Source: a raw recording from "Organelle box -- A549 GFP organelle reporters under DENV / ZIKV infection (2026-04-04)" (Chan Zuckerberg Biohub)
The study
Live A549 human lung adenocarcinoma cells, each well carrying one GFP-tagged organelle marker, were imaged in 3D every 6 hours on a spinning-disk confocal under three conditions: uninfected, Dengue-virus-infected and Zika-virus-infected. The collection lets organelles and cells be compared across these conditions over time.

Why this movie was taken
It is one of nine fields of the uninfected control well (C4) for RPL36, a ribosome marker; no virus was added here. Nobody chose it for what it shows, so it may be uneventful. Two grey panels show one field. Left: GFP-RPL36, the archive's maximum projection (may not span the cells' whole depth), reduced in size, gamma 0.7, fixed contrast; the brightest parts can saturate. Right: label-free phase, one plane. Virtual-stain channels are not shown. There are 5 frames, at 0, 6, 12, 18 and 24 h after the first frame, at 0.352 µm per pixel. Cells can move, divide or detach unseen between frames. Bleaching, drift and focus were not corrected. Fields of one well may overlap and are not independent replicates.

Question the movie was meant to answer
In uninfected cells, what do the RPL36 signal and the cells' number, shape and arrangement look like over 24 h, and do they change, as a baseline for the infected wells?

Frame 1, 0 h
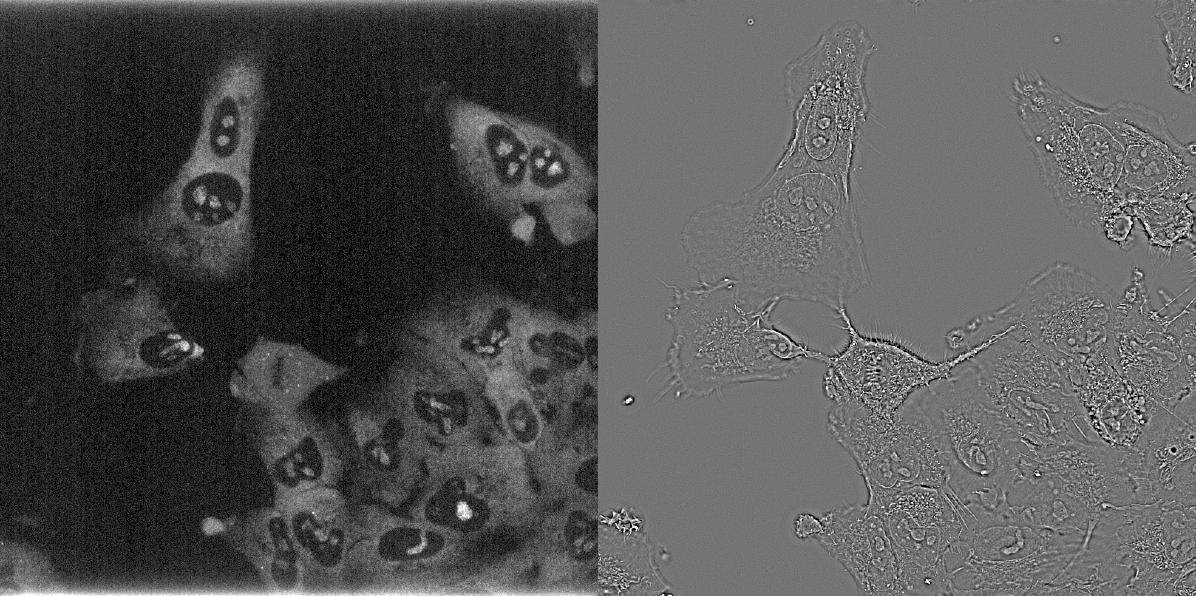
RPL36 is a protein of the large ribosomal subunit, so its GFP tag follows ribosomes from assembly to use. Ribosomal proteins are made in the cytoplasm, imported into the nucleus and built onto new rRNA in nucleoli; finished subunits are then exported to translate mRNA. Flaviviruses depend on those ribosomes to make their polyprotein, so this uninfected well shows how the marker and the cells behave without virus.

Most A549 cells look like ordinary interphase cells: they have an evenly labelled cytoplasm, a dark nucleoplasm and one to several bright nucleoli, consistent with active subunit production and little free RPL36 in the nucleoplasm. Many nuclei are lobed or indented, and nucleoli differ in number and shape between cells, a variability any infection effect must exceed.

The cells form an adherent epithelial sheet, with a few spread cells and small groups beside open substrate, which takes up roughly 40% of the field. At the sheet's edge, one cell is dividing: it has no nuclear outline or nucleoli, and RPL36 fills it except for a dark central bar about 10 µm long, matched by a band in phase. This is most likely a metaphase plate seen edge-on, with ribosomes excluded from the condensed chromosomes. The cell is partly retracted but still tethered by thin processes, so the population is proliferating.

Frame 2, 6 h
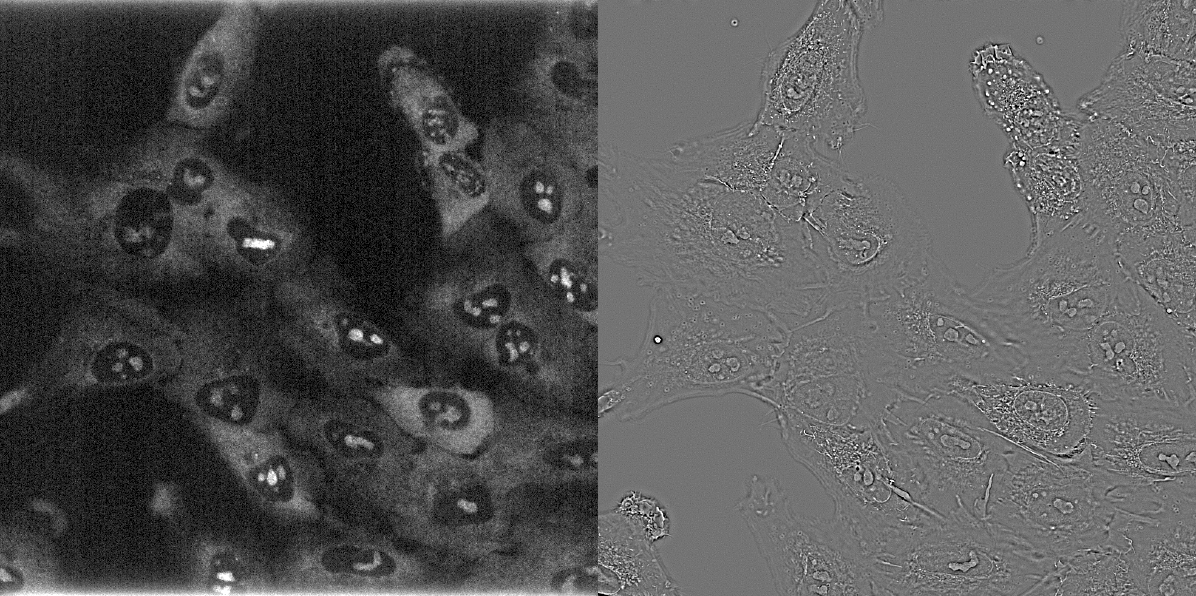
The A549 cells have spread and rearranged into a looser, flatter network covering much of the earlier central gap; open substrate falls from roughly 40% to a quarter of the field. The field itself has hardly moved: small marks on the substrate shifted by only about 6 µm, so spreading and migration are the cause. At least one cell can be matched, by its elongated nucleus and J-shaped nucleolus, and it travelled about 14 µm. Most others cannot, so extra nuclei may be immigrants or offspring. The metaphase cell is no longer recognisable; it has probably divided, but its daughters cannot be identified.

Two compact neighbours have matching nuclei with several to many small RPL36 foci instead of a few large nucleoli. They may be recent sisters whose nucleoli are still re-forming and fusing, though late G2 or stress could also fragment them.

Elsewhere, nucleoli stay bright, including one rod inside an otherwise dark, intact nucleus: an interphase nucleolus, not a metaphase plate. Ribosome assembly probably continues. RPL36 looks dimmer in the flattened cytoplasm but bright in compact cells, so thinning is a likely cause, although bleaching or focus may contribute.

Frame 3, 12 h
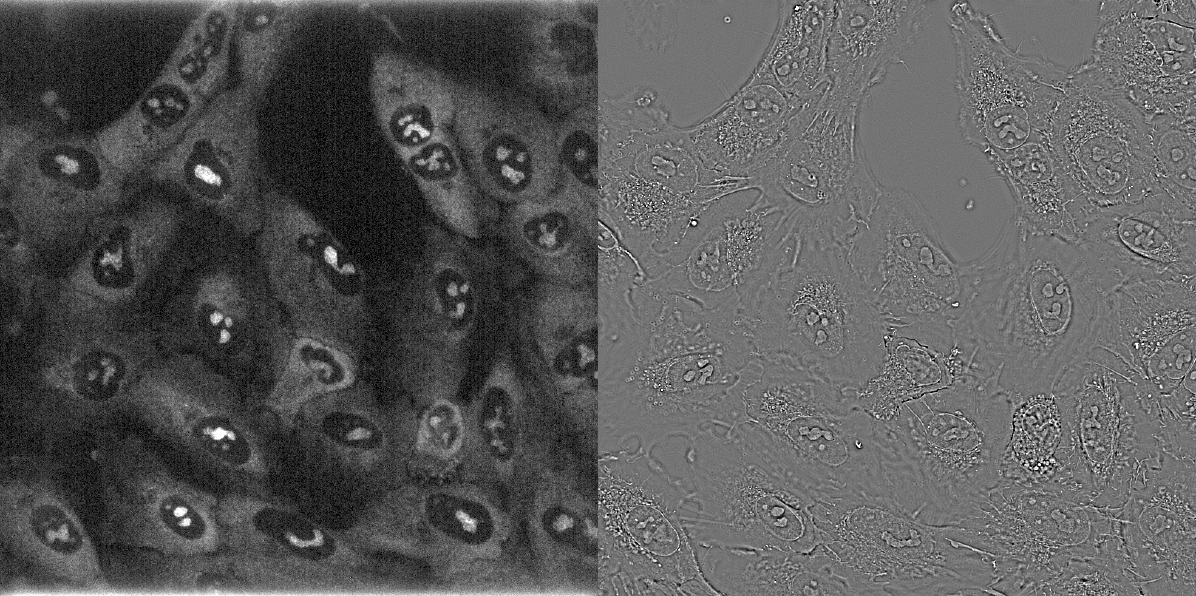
The A549 cells have closed most of the lower gap into a nearly continuous sheet, although an open cleft remains above; open substrate falls from about a quarter to a tenth of the field. Substrate marks shifted by under 3 µm, so spreading and migration did this. The cell with the J-shaped nucleolus moved about 20 µm, and one with a bright rod-shaped nucleolus about 27 µm. About 30 nuclei, partial ones included, are in view against roughly 24, which fits proliferation, but movement into the field could add as many. No mitotic figure is visible.

The paired cells beside the cleft are probably the same two seen at 6 h, having moved only about 7 µm. They are flatter, and their small RPL36 foci have given way to fewer, larger, brighter nucleoli. This supports recent sisters whose nucleoli fused as ribosome assembly resumed after mitosis, and argues against lasting stress.

Nucleoli elsewhere remain bright in dark nucleoplasm, and cytoplasmic RPL36 is no dimmer than at 6 h, so progressive bleaching looks less likely.

One small, contracted, granular cell shows weaker contrast between nucleus and cytoplasm, but it keeps a rounded nucleus with nucleoli. Its thicker, rounded body probably accounts for the paler nucleus; it may be stressed or preparing to divide, and without virus such cells belong to the baseline.

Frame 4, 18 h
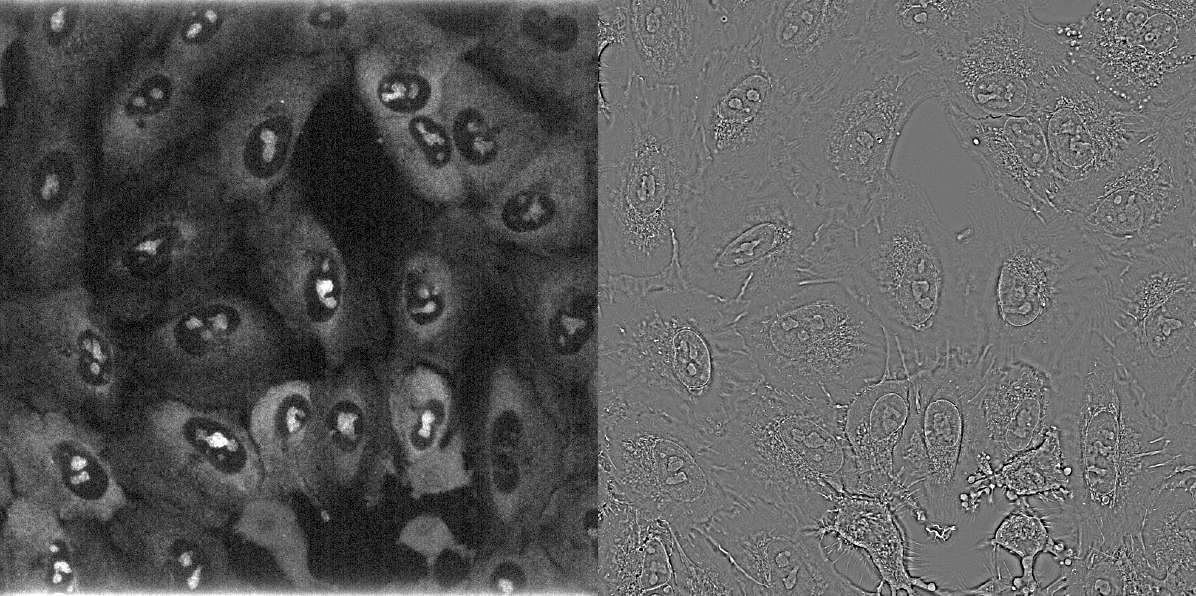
The A549 sheet keeps closing its upper cleft, now reduced to a small pocket between converging cells, while the lower sheet loosens. There, at least three cells have contracted, with retraction fibres or surface blebs in phase and open substrate beside them. RPL36 fills them almost evenly, with no dark nucleus or bright nucleoli; the two rounder parts show only a faint inner shadow. This resembles the metaphase cell at 0 h, but no chromosome plate is visible. Two blebbing neighbours could be daughters just after mitosis, before nucleoli re-form; early death, or cytoplasm thick enough to hide the nucleus, would also fit. The granular cell seen at 12 h lay in this region and may be among them, but cannot be traced securely.

The other cells look healthy. Several nuclei can be matched by nucleolar shape, including the presumed sisters beside the cleft, whose nucleoli remain few and large; this supports completed post-mitotic fusion. RPL36 stays bright in nucleoli, so ribosome assembly probably continues. About 29 nuclei are visible besides the contracted cells, so there is no clear net growth since 12 h. Contraction and blebbing here occur without virus.

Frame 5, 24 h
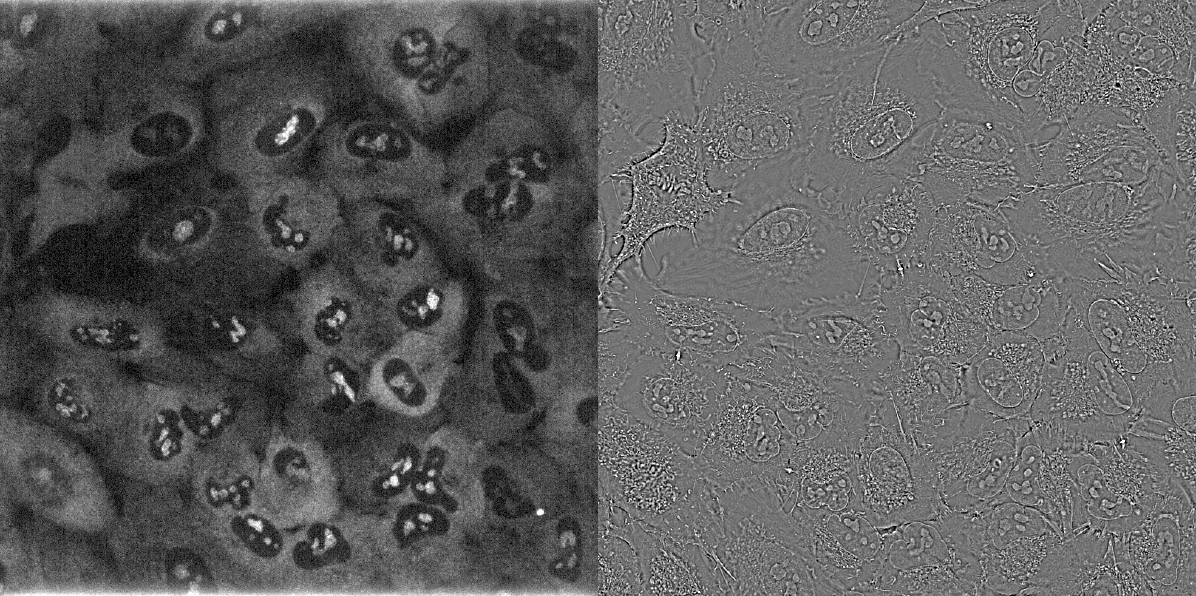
A second A549 cell is dividing. One spiky, contracted cell at the edge of the field has no nuclear outline or nucleoli, and RPL36 fills it except for a narrow dark bar about 10 µm long, matched in phase by a band like that of the 0 h cell: most likely a metaphase plate. Its retraction fibres fit mitosis, when cells dismantle focal adhesions (PMC9106588).

The sheet is denser, with about 38 interphase nuclei against roughly 29, and the upper pocket has closed. The field moved only about 2 µm, and several upper nuclei probably match those at 18 h by position and nucleolar shape, so this is the same area. In the lower part almost none match: cells have moved in or divided, or their nuclei have changed shape. The presumed sisters and blebbing cells cannot be followed there, leaving their fates unknown.

RPL36 keeps its baseline pattern of bright nucleoli, dark nucleoplasm and labelled cytoplasm, so ribosome production probably continues. Many lower nuclei are lobed or clustered with several small nucleoli, suggesting multinucleate or irregular cells within normal variability.

A large granular cell shows only a faint nucleus and nucleolus, probably because ribosome-rich cytoplasm above and below it is projected over them.

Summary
RPL36 joins large ribosomal subunits in nucleoli and leaves with them to translate in the cytoplasm. Most uninfected A549 cells therefore show bright nucleoli, dark nucleoplasm and labelled cytoplasm at every time point, which fits continuing ribosome production, although a static signal cannot measure its rate. Cells were probably in metaphase at 0 h and again at 24 h, one each time, with RPL36 excluded from a central bar matched in phase. The field stayed within about 11 µm throughout, so the changes belong to the cells: they spread and migrated until substrate that was roughly 40% open at 0 h was about a quarter open at 6 h, a tenth at 12 h and almost covered by 24 h. A compact pair beside the upper cleft, probably recent sisters, flattened between 6 and 12 h while small nucleolar foci became fewer, larger nucleoli, and stayed so at 18 h. Several cells were contracted or blebbing at 18 h, fate unknown. At 24 h the sheet was denser, with many lobed nuclei in its lower part.

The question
The movie answers this largely for one field. All five frames show the RPL36 pattern clearly: it persists over 24 h without progressive dimming, while nucleolar number, shape and brightness vary widely between cells. Cells are mostly flat and spread, with a few compact, contracted or mitotic; such cells occur without virus. Arrangement changes from scattered groups and a partial sheet to a nearly continuous one. Individual cells can be followed only in part, moving roughly 3 to 27 µm in 6 h. About 20, 24, 30, 32 and 39 cells or nuclei, dividing and contracted cells included, were visible from 0 to 24 h. This near doubling fits the 19 h doubling time reported for A549 (PMC6039982), but cells crossing the field's edge prevent a growth estimate. One field cannot set the baseline, and this movie contains no infected comparison.

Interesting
1. The paired cells' small RPL36 foci consolidated between 6 and 12 h. This could show nucleoli re-forming and fusing after mitosis; I am moderately confident, because division itself was unseen. Imaging every few minutes with a chromatin and a nucleolar marker would test it.

2. Contracted cells with nearly even RPL36 and no clear nucleus recur. At 0 and 24 h one such cell holds a chromosome-like bar and is probably in metaphase, so an infected-well count of "cells without nuclei" would include mitoses. Those at 18 h show no plate and could be just after mitosis, dying, or simply thick enough for cytoplasm to hide the nucleus; my confidence in any one is low. Full z-stacks with DNA, caspase and membrane-integrity dyes would separate these.

3. Lobed or clustered nuclei were common in the crowded cells at 0 and 24 h, while nuclei in the more spread cells at 12 and 18 h were mostly smooth ovals. Crowding might deform nuclei, or local groups might be multinucleate or genomically irregular. The link is tentative because the lobed nuclei at 24 h could not be matched to earlier ones, although the field was the same. Measuring nuclear shape against local density across wells, then plating at controlled densities with a lamina marker, would test it.

